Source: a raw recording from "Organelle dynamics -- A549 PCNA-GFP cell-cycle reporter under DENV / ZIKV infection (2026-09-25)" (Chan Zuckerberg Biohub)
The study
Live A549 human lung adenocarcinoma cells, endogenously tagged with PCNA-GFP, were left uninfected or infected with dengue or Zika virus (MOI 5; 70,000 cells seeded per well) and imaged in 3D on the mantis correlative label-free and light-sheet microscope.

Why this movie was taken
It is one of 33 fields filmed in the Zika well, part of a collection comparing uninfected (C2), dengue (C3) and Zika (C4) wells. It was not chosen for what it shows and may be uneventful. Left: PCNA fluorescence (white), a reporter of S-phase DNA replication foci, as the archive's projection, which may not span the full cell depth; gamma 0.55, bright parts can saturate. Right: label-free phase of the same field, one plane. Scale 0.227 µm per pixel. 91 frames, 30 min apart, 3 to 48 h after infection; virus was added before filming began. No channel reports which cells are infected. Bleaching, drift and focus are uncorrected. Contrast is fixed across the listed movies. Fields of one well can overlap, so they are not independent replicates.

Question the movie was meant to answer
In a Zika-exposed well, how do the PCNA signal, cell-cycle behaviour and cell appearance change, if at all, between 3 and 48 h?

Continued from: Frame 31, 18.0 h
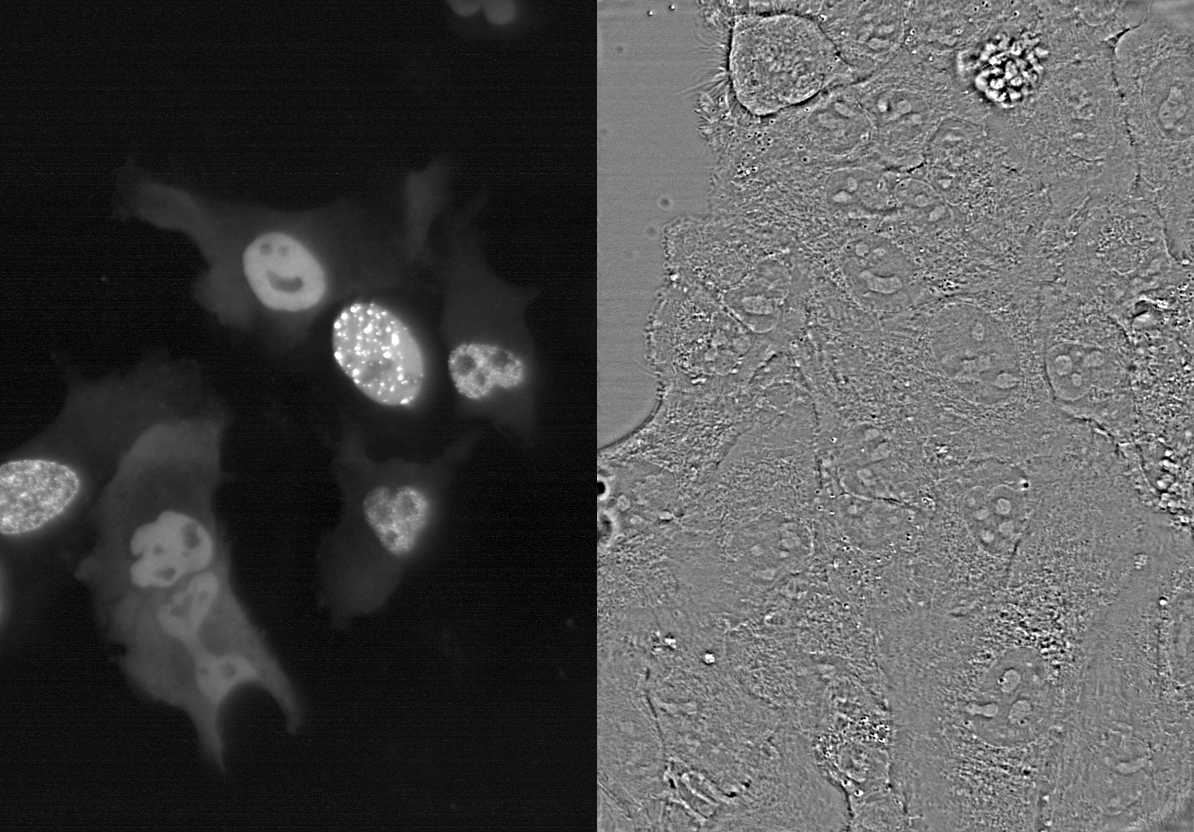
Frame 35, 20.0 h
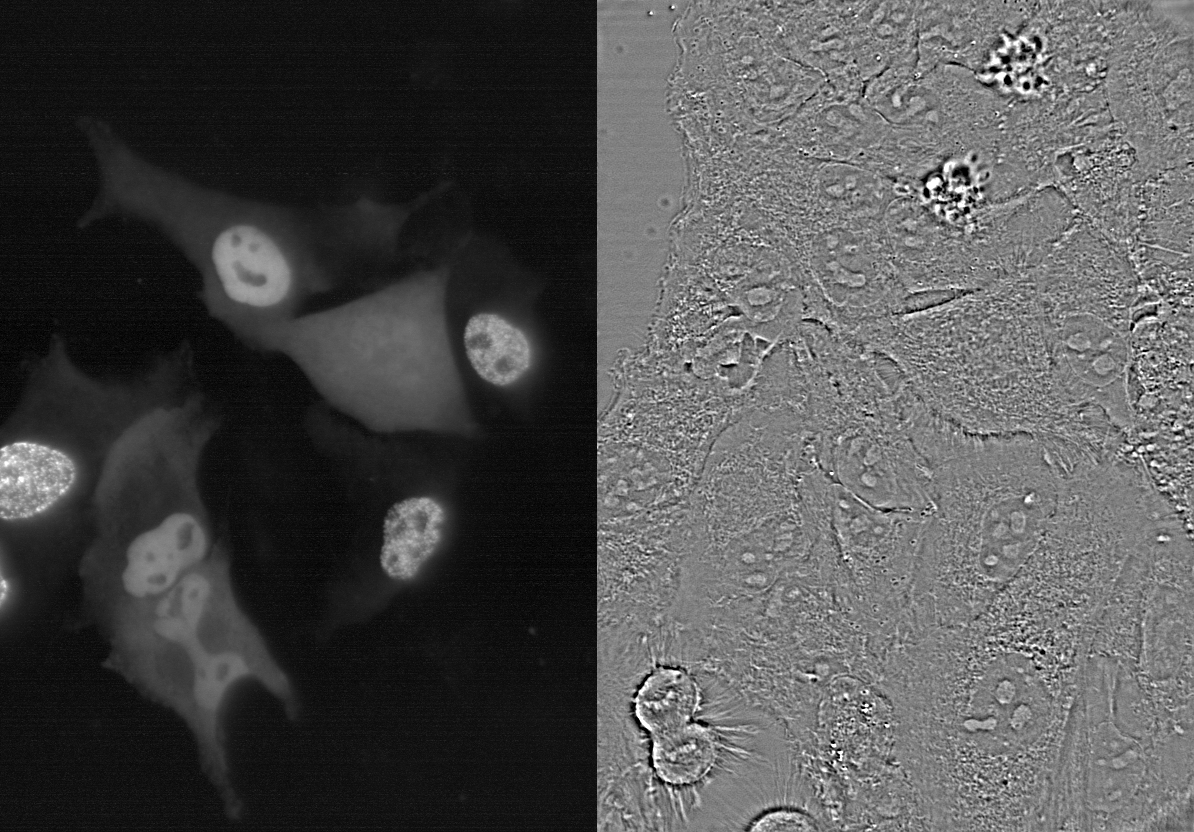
The lower central cell completes its long S phase and enters mitosis, so this cell escapes both a replication block and a G2 arrest. Its large late PCNA clusters almost all dissolve between 18.0 and 18.5 h, leaving a few specks in a bright, smooth nucleus as the clamps unload. At 20.0 h PCNA fills the still angular cell, as expected after envelope breakdown before rounding. S phase thus took about 12.5 h, but G2 only about 1.5 h.

Both 13 h daughters keep dense foci, and their indented nuclei become larger and rounder, probably as chromatin decondenses and import continues. The edge cell's foci become brighter and coarser, consistent with mid to late S. The upper central nucleus and the lobed and dumbbell nuclei remain smooth.

A second untagged cell breaks into blebs at 18.5 h and stays that way, probably another apoptosis, while a new pair of spheres with retraction fibres suggests division. Death and proliferation coexist, without evidence linking either to infection.

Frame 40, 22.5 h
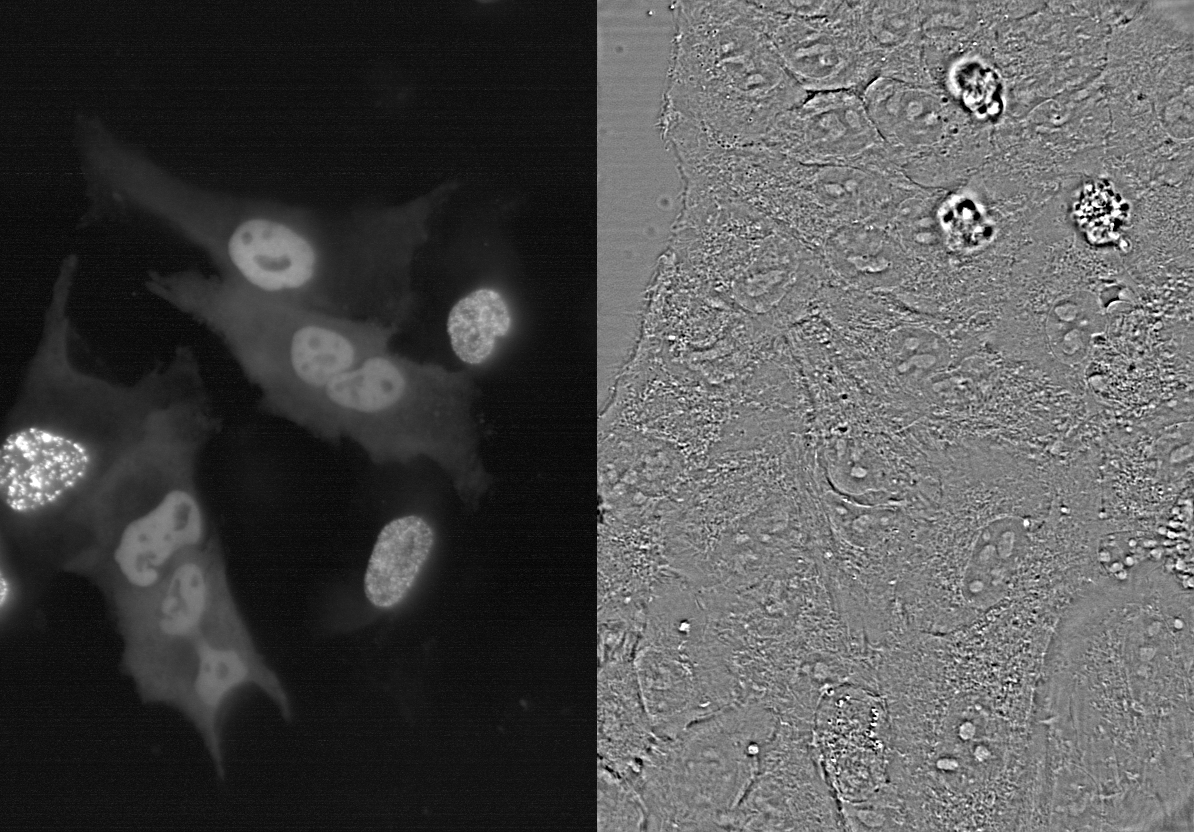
The central cell completes mitosis after its long S phase. It rounds at 20.5 h, and by 21.0 h two blebbing daughters are spreading, each with a faint nucleus; PCNA concentrates there further by 21.5 h as import through the rebuilt envelopes resumes. The daughters' boundary, clear at 21.0 h, is then lost and their nuclei press together. They may simply overlap, or the furrow may have regressed to leave one binucleate cell; PCNA does not mark membranes, so this is unresolved.

The edge cell's foci become large and bright by 22.5 h, indicating late S. The 13 h daughters still replicate in enlarging nuclei, while the upper central nucleus and the lobed and dumbbell nuclei stay smooth.

The untagged pair flattens by 20.5 h, supporting division. The two earlier blebbed bodies compact, and a third cell fragments from 21.5 h and condenses, as in apoptosis. Visible death is accumulating, but no evidence ties it to Zika rather than normal culture turnover.

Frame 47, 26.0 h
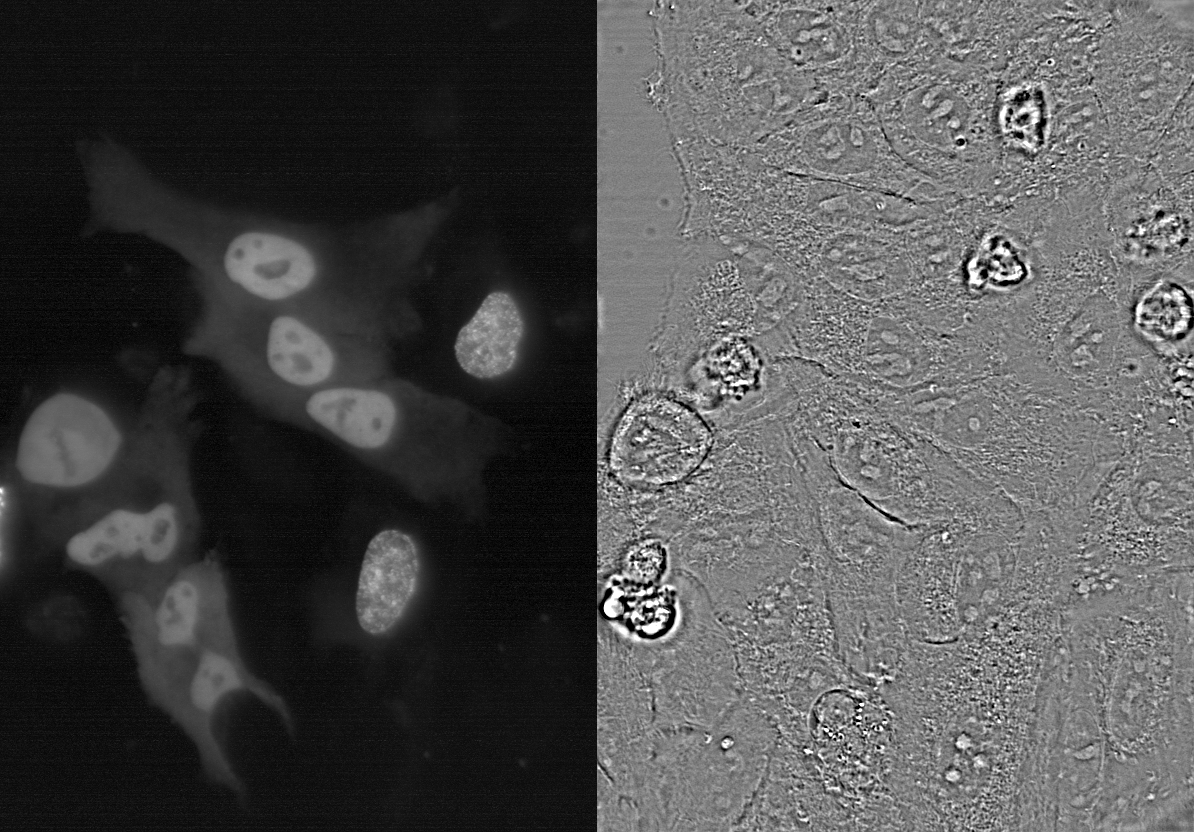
The tagged edge cell finishes replication and reaches mitosis, while death around it increases. Its late PCNA foci become fewer and larger at 23.0 h, then are gone by 23.5 h, leaving a bright, smooth nucleus as clamps unload. PCNA fills the cell at 25.5 h after envelope breakdown, and by 26.0 h the rounded cell has a dark central bar, probably aligned chromosomes excluding the now soluble PCNA. G2 lasted about 2 h. If this is the daughter born near 6 h, its whole cycle took about 20 h, with no sign of a block.

The central daughters' nuclei separate, so their pressing together was temporary, but binucleation remains unresolved. The 13 h daughters still replicate after about 9 h, and the smooth upper nucleus and misshapen nuclei stay without foci.

At least two more untagged cells break up and condense, and a blebbed body enters at the field edge. This resembles apoptosis. A viral cause is plausible but not assured: in other work, wild-type A549 cells survived low-dose Zika for six days, and apoptosis appeared when the RNA sensor RIG-I was removed (PMC7349056). Only comparison with the uninfected well could test it here.

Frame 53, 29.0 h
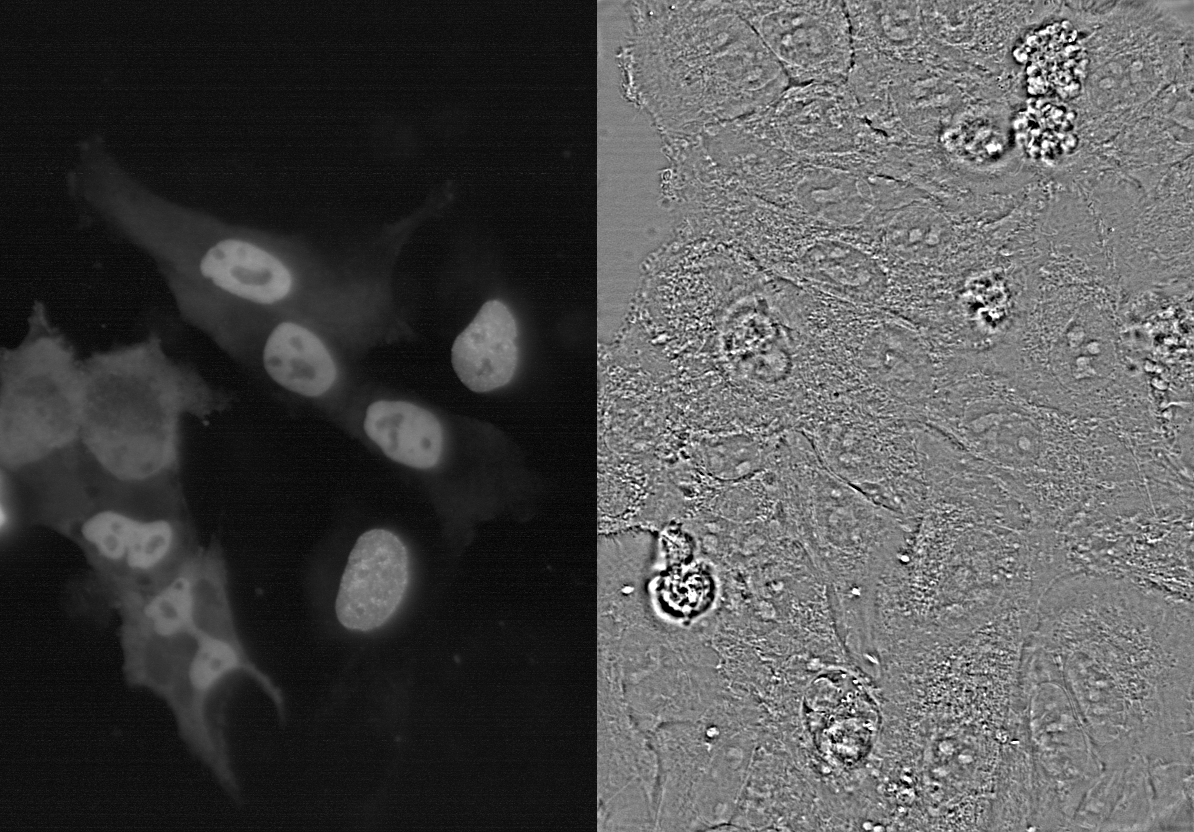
The edge cell completes mitosis, and the 13 h daughters come to the end of replication. The edge cell's aligned-chromosome bar is gone by 26.5 h, two daughters pull apart by 27.0 h, and both spread by 27.5 h. In one daughter a nucleus with dark nucleoli is recognisable by 28 to 29 h as a cap holding only about a quarter more PCNA than the cytoplasm, so its import lags behind that of earlier daughters. The cap is pressed against a large round zone poor in PCNA but granular in phase, so this looks like packed membranes or organelles rather than a fluid vacuole. A similar zone has filled the hollow of the dumbbell's neck since about 20 h. In other work, Zika and remodelled ER gather on one side of the nucleus in A549 cells (PMC13288479); that match is a guess here.

The 13 h daughters' foci become coarser by 27.0 to 28.5 h. The upper sister's then clear between 28.5 and 29.0 h, leaving a smooth nucleus, and the lower's fade more gradually. Since a neighbouring nucleus keeps its sharpness, this is probably clamp unloading after about 12 h of S phase. The central daughters stay smooth and move apart, favouring two separate cells.

More untagged cells break into blebs at the far edge from 28.0 h, and a granular lower cell contracts, possibly dying.

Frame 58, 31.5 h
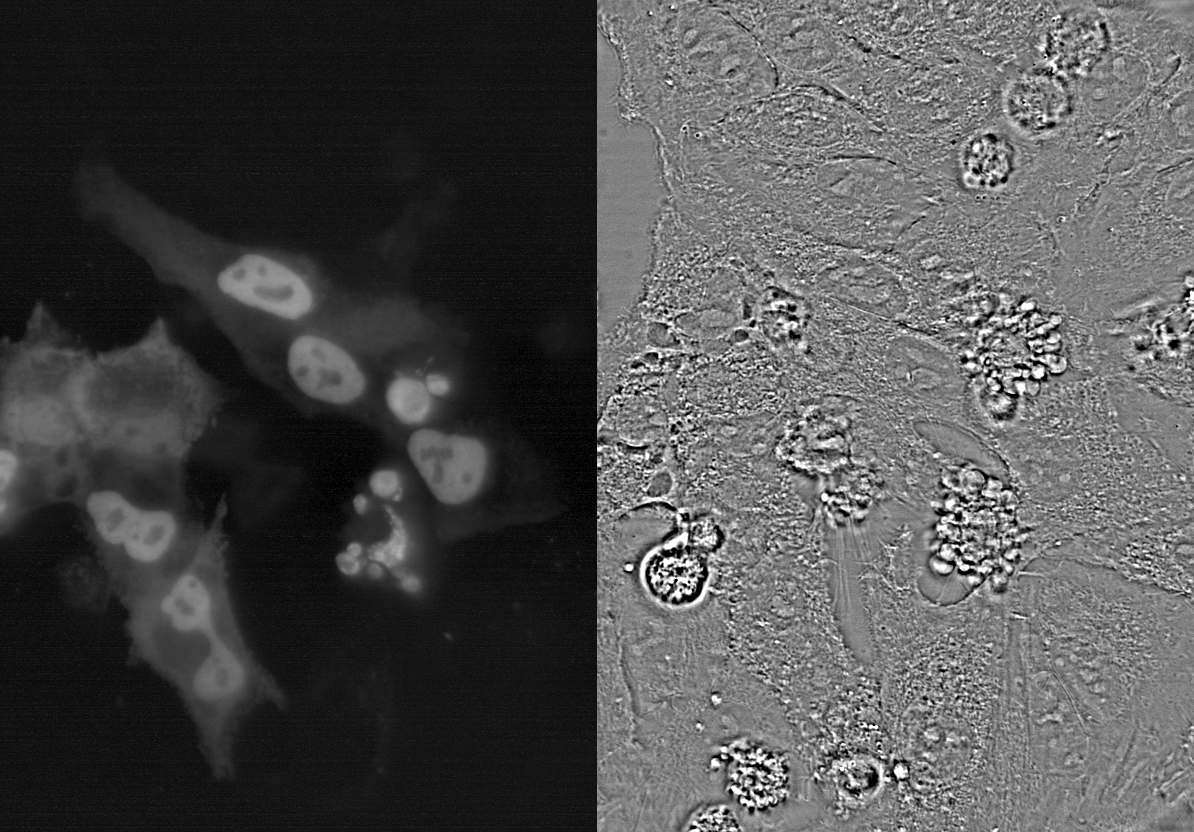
Both daughters of the 13 h division die within the same half hour, having apparently finished replication without reaching mitosis. At 31.0 h their nuclei were intact: the upper had been smooth around its nucleoli since 29.0 h, as in G2, and the lower kept only a faint speckle. By 31.5 h both cells have blebbed, the upper nucleus condensing into a bright ball with small fragments and the lower into beads and a crescent. This strongly suggests apoptosis, with caspases dismantling the nucleus. In other work, sisters often die nearly together because they inherit similar protein levels. Earlier tagged cells divided 1 to 2 h after their foci cleared, so these may have been delayed in G2, but PCNA cannot show whether DNA damage, Zika or both triggered death.

An untagged neighbour contracts at 31.0 h, leaving retraction fibres, and is two blebbing bodies by 31.5 h, so it is probably dividing. Another untagged cell breaks up near the lower edge from 30.5 h. Death is accelerating, making a viral contribution more plausible without proving it.

The visible edge daughter's nucleus is still only slightly richer in PCNA than its cytoplasm 4 h after spreading. The central daughters remain smooth about 10 h after division, suggesting prolonged G1 or arrest.

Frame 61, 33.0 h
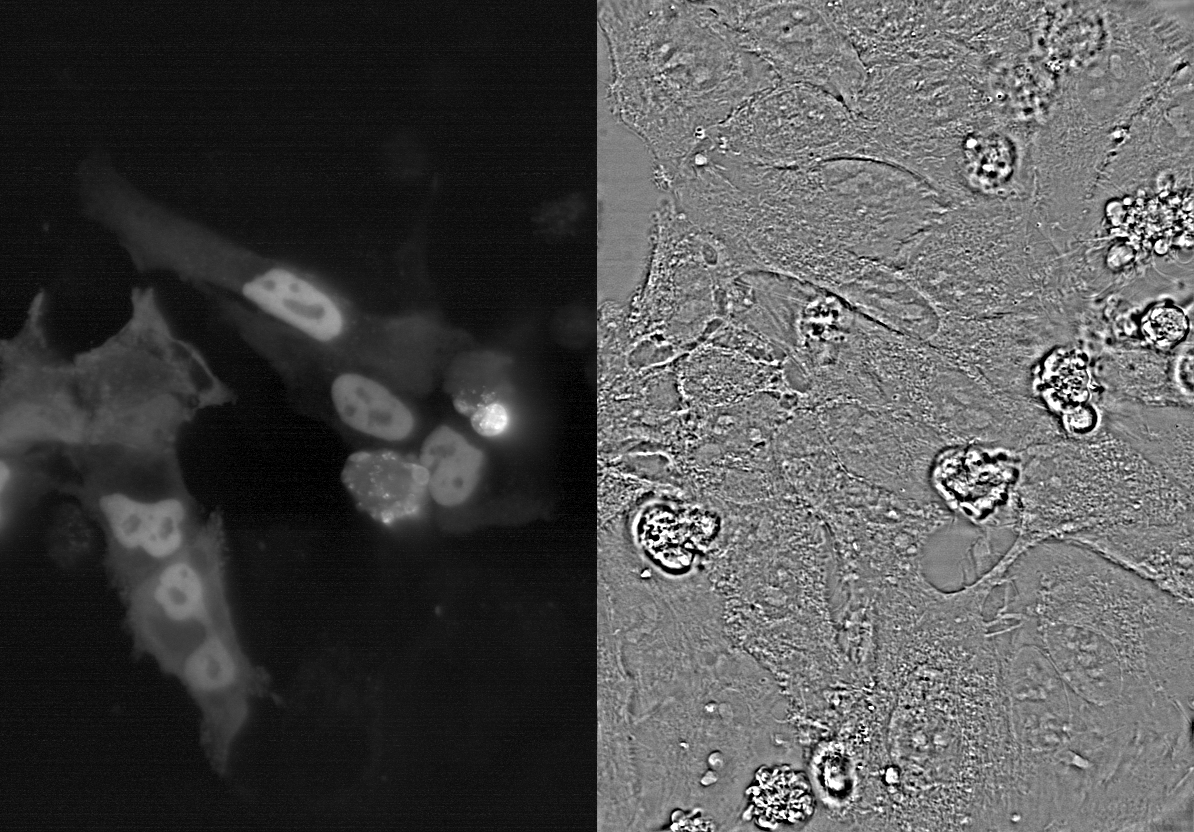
The dying 13 h sisters complete apoptosis in two ways. The upper cell shrinks around one increasingly bright PCNA ball with scattered granules. In the lower, the nuclear fragments become ring-edged beads at 32.0 h, then give way to diffuse PCNA with specks throughout the body by 32.5 to 33.0 h, as though the protein leaks from failing fragments. Its blebs draw in as the cell compacts.

Mitosis persists alongside this death: the untagged pair of blebbing bodies flattens into granular cytoplasm by 32.0 h and spreads into the adjacent gap, as daughters do. Another untagged cell blebs at the far edge by 32.5 h.

In the visible edge daughter, the nucleus remains a pale, nucleolus-bearing cap flattened against its round, granular, PCNA-poor zone. Separately, empty-looking pockets open behind its thin margin, without PCNA and smooth in phase. In other work, Zika causes ER-derived vacuoles (PMC6971992), but gaps in a retracting lamella would look the same. The upper and central nuclei remain smooth, outside S phase.

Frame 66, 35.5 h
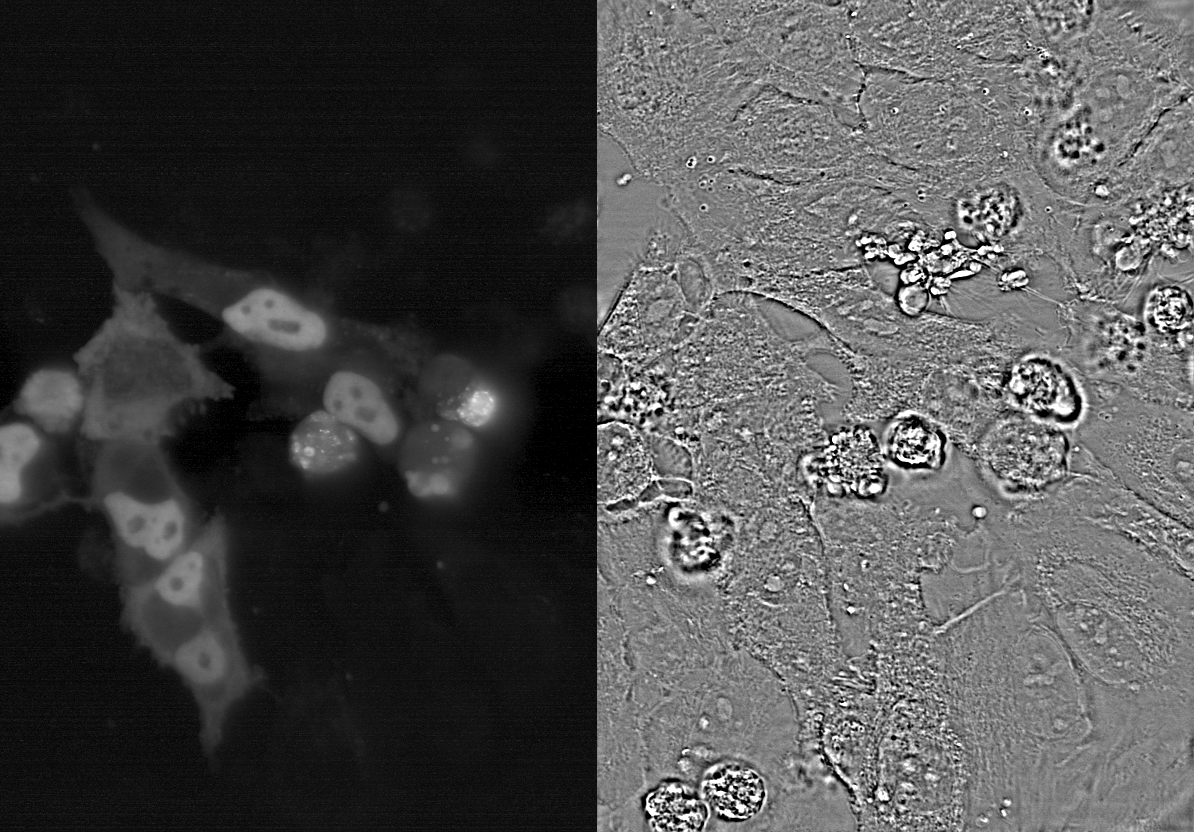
Death now reaches cells that were not replicating, so it is not tied to S phase or its end. One of the two central daughters keeps a smooth nucleus through 33.5 h, then by 34.0 h blebs and splits its PCNA into several clumps, about 13 h after its birth and without foci having been seen. That speed and pattern fit apoptosis. Its sister is still intact and smooth.

The edge daughters also decline. One blebs at 35.0 h and is a sphere filled with PCNA by 35.5 h. Only 8 h after its birth, and with no replication foci seen since, it is more likely dying than re-entering mitosis. Its sister draws in to a spiky-edged polygon, its nucleus still a cap against the PCNA-poor zone, and is probably losing adhesion.

The lower 13 h corpse vanishes at 35.0 h and reappears displaced, so it has probably detached. At least two untagged cells bleb or shatter from 35.0 h, opening gaps in the sheet. The clustering of deaths fits late Zika cytopathology, but remains unproven. The upper nucleus and misshapen nuclei stay without foci.

